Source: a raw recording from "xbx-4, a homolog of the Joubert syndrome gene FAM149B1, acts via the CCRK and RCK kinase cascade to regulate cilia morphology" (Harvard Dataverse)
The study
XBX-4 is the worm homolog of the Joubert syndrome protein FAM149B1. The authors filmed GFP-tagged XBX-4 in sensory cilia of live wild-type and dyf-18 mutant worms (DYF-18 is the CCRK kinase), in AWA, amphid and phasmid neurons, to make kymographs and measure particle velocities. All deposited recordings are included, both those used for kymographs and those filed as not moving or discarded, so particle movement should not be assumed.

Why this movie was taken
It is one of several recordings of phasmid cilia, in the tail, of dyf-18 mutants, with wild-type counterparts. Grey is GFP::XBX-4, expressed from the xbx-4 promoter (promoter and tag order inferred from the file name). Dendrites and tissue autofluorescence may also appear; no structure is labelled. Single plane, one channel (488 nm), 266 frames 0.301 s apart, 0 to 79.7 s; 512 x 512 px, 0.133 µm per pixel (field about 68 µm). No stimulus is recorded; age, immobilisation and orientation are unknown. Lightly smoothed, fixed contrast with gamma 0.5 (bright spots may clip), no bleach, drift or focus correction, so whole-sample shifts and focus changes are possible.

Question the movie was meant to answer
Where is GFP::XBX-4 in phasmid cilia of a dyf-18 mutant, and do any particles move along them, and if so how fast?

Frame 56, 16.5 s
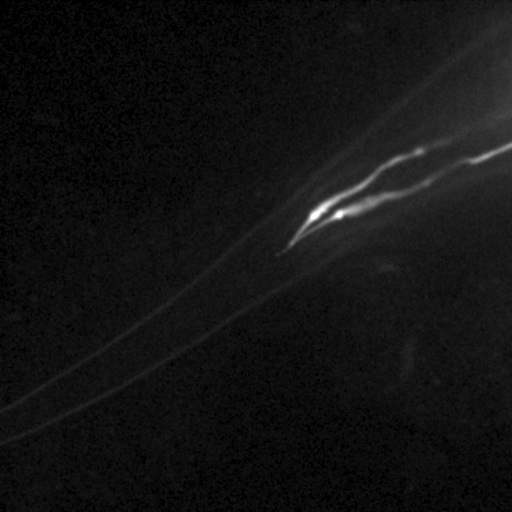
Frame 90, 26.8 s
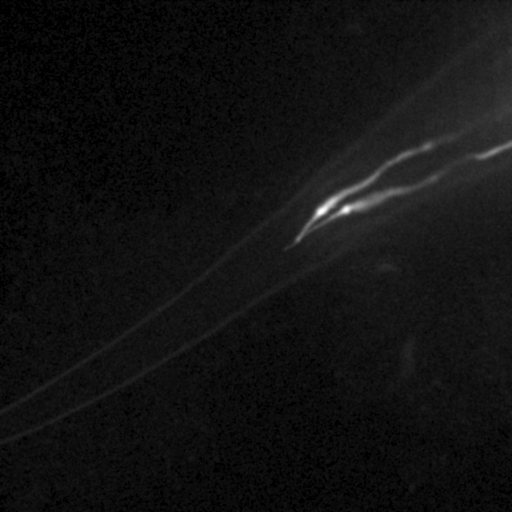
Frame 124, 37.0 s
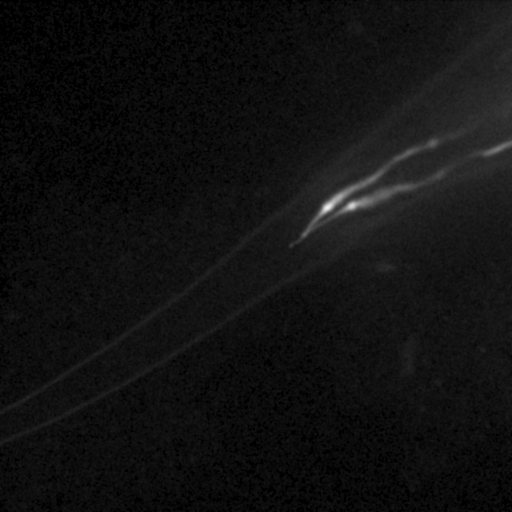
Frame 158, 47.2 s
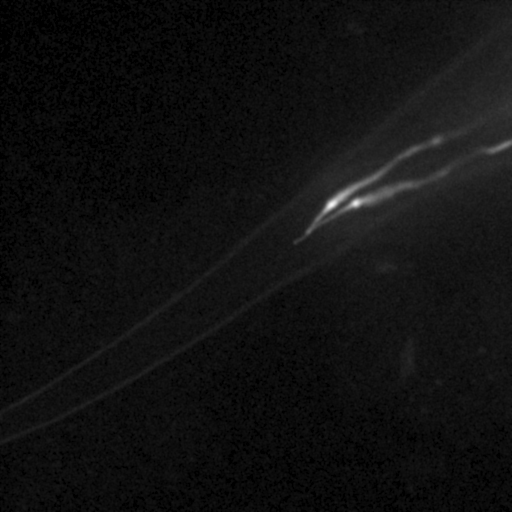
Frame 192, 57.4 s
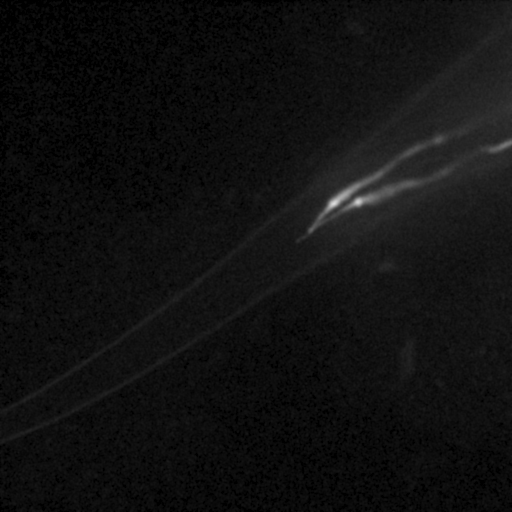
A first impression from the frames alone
XBX-4 particles move outward at only about 0.3-0.4 µm/s in both cilia. My full-rate notes, measured relative to the moving bases, follow particles at about 0.3 µm/s in the cilium with the nearer base (14-26 s and 56-67 s) and just under 0.4 µm/s in the other (9-18 s and 26-35 s). The headward glide runs the opposite way and had almost stopped for the last track, so drift cannot produce them. Published worm middle-segment IFT is about 0.75-0.8 µm/s, and kinesin-II alone about 0.55 µm/s (PMC3112216). Inference: XBX-4 may ride slowed or pausing trains in the dyf-18 mutant, detach and reattach repeatedly, or use a transport mode other than steady IFT. The contact sheets are too sparse to show the tracks, and two wild-type and two other dyf-18 recordings gave no equally clear slow tracks, so a mutant effect is not shown.

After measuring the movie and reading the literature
XBX-4 creeps slowly outward in one mutant's cilia
In both tail cilia filmed in one worm lacking the kinase DYF-18, spots of the tagged cilium protein XBX-4 really do crawl from base to tip, nine measured tracks at about 0.25-0.5 micrometres per second, slower than published cilium transport, but the other movies do not show whether the missing kinase is the reason.

Cilia are built by trains of proteins hauled outward by kinesin-2 motors. The question was whether GFP::XBX-4 in a dyf-18 mutant's phasmid cilia moves outward at only 0.3-0.4 µm/s, and whether that means slowed or intermittent train riding.

What could not be tested comes first. There is no motor marker, no usable wild-type speed distribution and no blind scoring, so cause and mechanism are open. An automatic search for slow tracks does not separate genotypes: one wild-type movie gives 3 outward and 1 inward detections, the same as dyf-18 movie 146.

The movement itself is real in 2 of 2 cilia of this one animal. With each frame locked to the gliding bases, kymographs show repeated, nearly parallel outward streaks. Nine of nine hand-seeded tracks run outward over 2.0-5.3 µm at 0.25-0.49 µm/s, seven of them within 0.30-0.40. Correlation between points 1-2 µm apart gives 0.37-0.47 µm/s without picking tracks, and shear analysis peaks outward, well above a null that destroys timing. Slow detections are 3 outward to 0 inward in one cilium, 7 to 0 in the other.

Processing is unlikely to have made them. The data are a single plane, not a projection; streaks are visible before spatial high-pass filtering; drift would give at most about 0.11 µm/s, and 0.02 during the last track. Lines beside the cilia lack the one-way pattern, though one of four gives weak hits in both directions. Against uniform slowness, some tracks quicken distally, one cilium has a weaker inward lobe, and a fast population in cilium A is not excluded, because only 1 of 12 test tracks was recovered.

In other movies, none of five is equally clear. Movie 147 has slower streaks, 146 a doubtful set, and 163 goes the other way. Idealised slow tracks planted in wild type were recovered every time, but the ambiguous wt_212 candidate, next to a brightness step, stops me calling wild type clean.

The nearest opened result is 0.75-0.79 µm/s in normal middle segments, 0.55 in osm-3 mutants. Slowed kinesin-2 is plausible because loss of DYF-5, downstream of DYF-18, is reported by title to reduce its speed. Intermittent riding or imaging conditions would also do. The source deposit lists XBX-4 kymographs and velocities for this genotype, but the paper was unreadable, so even the speed may not be new. Needed: matched wild-type speeds and a red IFT marker in the same cilium.

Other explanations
1. Slow movement from imaging conditions or animal health rather than genotype: about 30%. For: one animal dominates; temperature, anaesthetic and age unrecorded. Against: nothing direct. Test needed: matched wild-type speeds; cannot be run on these two wild-type movies.

2. A slow or intermittent mode of XBX-4 present in wild type too: about 25%. For: wt_212 candidate at 0.26-0.33 µm/s; kinesin-II in phasmid cilia moves at 0.1-0.35 µm/s across the transition zone and its low apparent speed comes from detaching and reattaching (PMC11043347). Against: main-movie tracks extend beyond a roughly 1 µm transition zone; injected 10-20% slow tracks were recovered 12/12 in both wild-type movies, so equally bright, well-shaped tracks should have been found. Limits: injections are idealised, and no un-injected false-hit rate was run.

3. Movement, refocus, registration or processing artefact: about 2% for the main movie, about 30% for 146 and 147. Against, main movie: a lab-fixed structure would appear at no more than about 0.11 µm/s; tracks start at different times in the two cilia; flanks lack the one-way pattern. For, in 146 and 147: jitter and focus steps in 146, sign-changing correlation velocities in both. Separate registration of each cilium was not run.

4. Diffusion or bleaching waves: below 1%. Against: lag grows with distance at constant speed.

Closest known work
Nearest opened: PMC3112216 (passages). Same: kymograph speeds of GFP cargo in worm sensory cilia. Differs: IFT-dynein parts, normal kinases, 0.75-0.79 µm/s (0.55 in osm-3). Left as new here: only slower XBX-4 speeds in one dyf-18 animal, and the source deposit may already hold them.
PMC11043347: opened (passages). Wild-type phasmid kinesin-II 0.1-0.35 µm/s across the transition zone, then faster; similar speed, different region and label.
PMC8692433 (source): tried, unreadable. Same strain type and cilia; its deposit quantifies speeds.
PMC1855366 Burghoorn 2007: not opened; title only, in the reference list of PMC11217292 (opened in part). Kinase loss in the same pathway slows kinesin-2; motors and dyf-5, not XBX-4 and dyf-18.
Yi et al. 2018 (MAK and CCRK, kinesin-2 motility): memory only; search did not find it. If recalled correctly, the nearest precedent for dyf-18 itself.
PMC9391949, PMC13126320: opened (passages); no XBX-4 speeds in the passages returned.

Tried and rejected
Normalising with a time-smoothed frame mean left bands from focus steps; replaced. The first unfiltered line search gave false fast hits at 1.3-1.5 µm/s in wild type from jitter; spatial high-pass added. Pair-correlation velocities in the other dyf-18 movies changed sign or value with distance, which counts against firm speeds there. Faint fast signals in wt_210 (about 1.0-1.3 µm/s; 1.77 against 1.44) may be ordinary IFT or jitter; not claimed. The second wild-type bundle in wt_212 was registered but blurred and not scored. My first draft called the reader too cautious about the other movies; withdrawn, since none is equally clear.

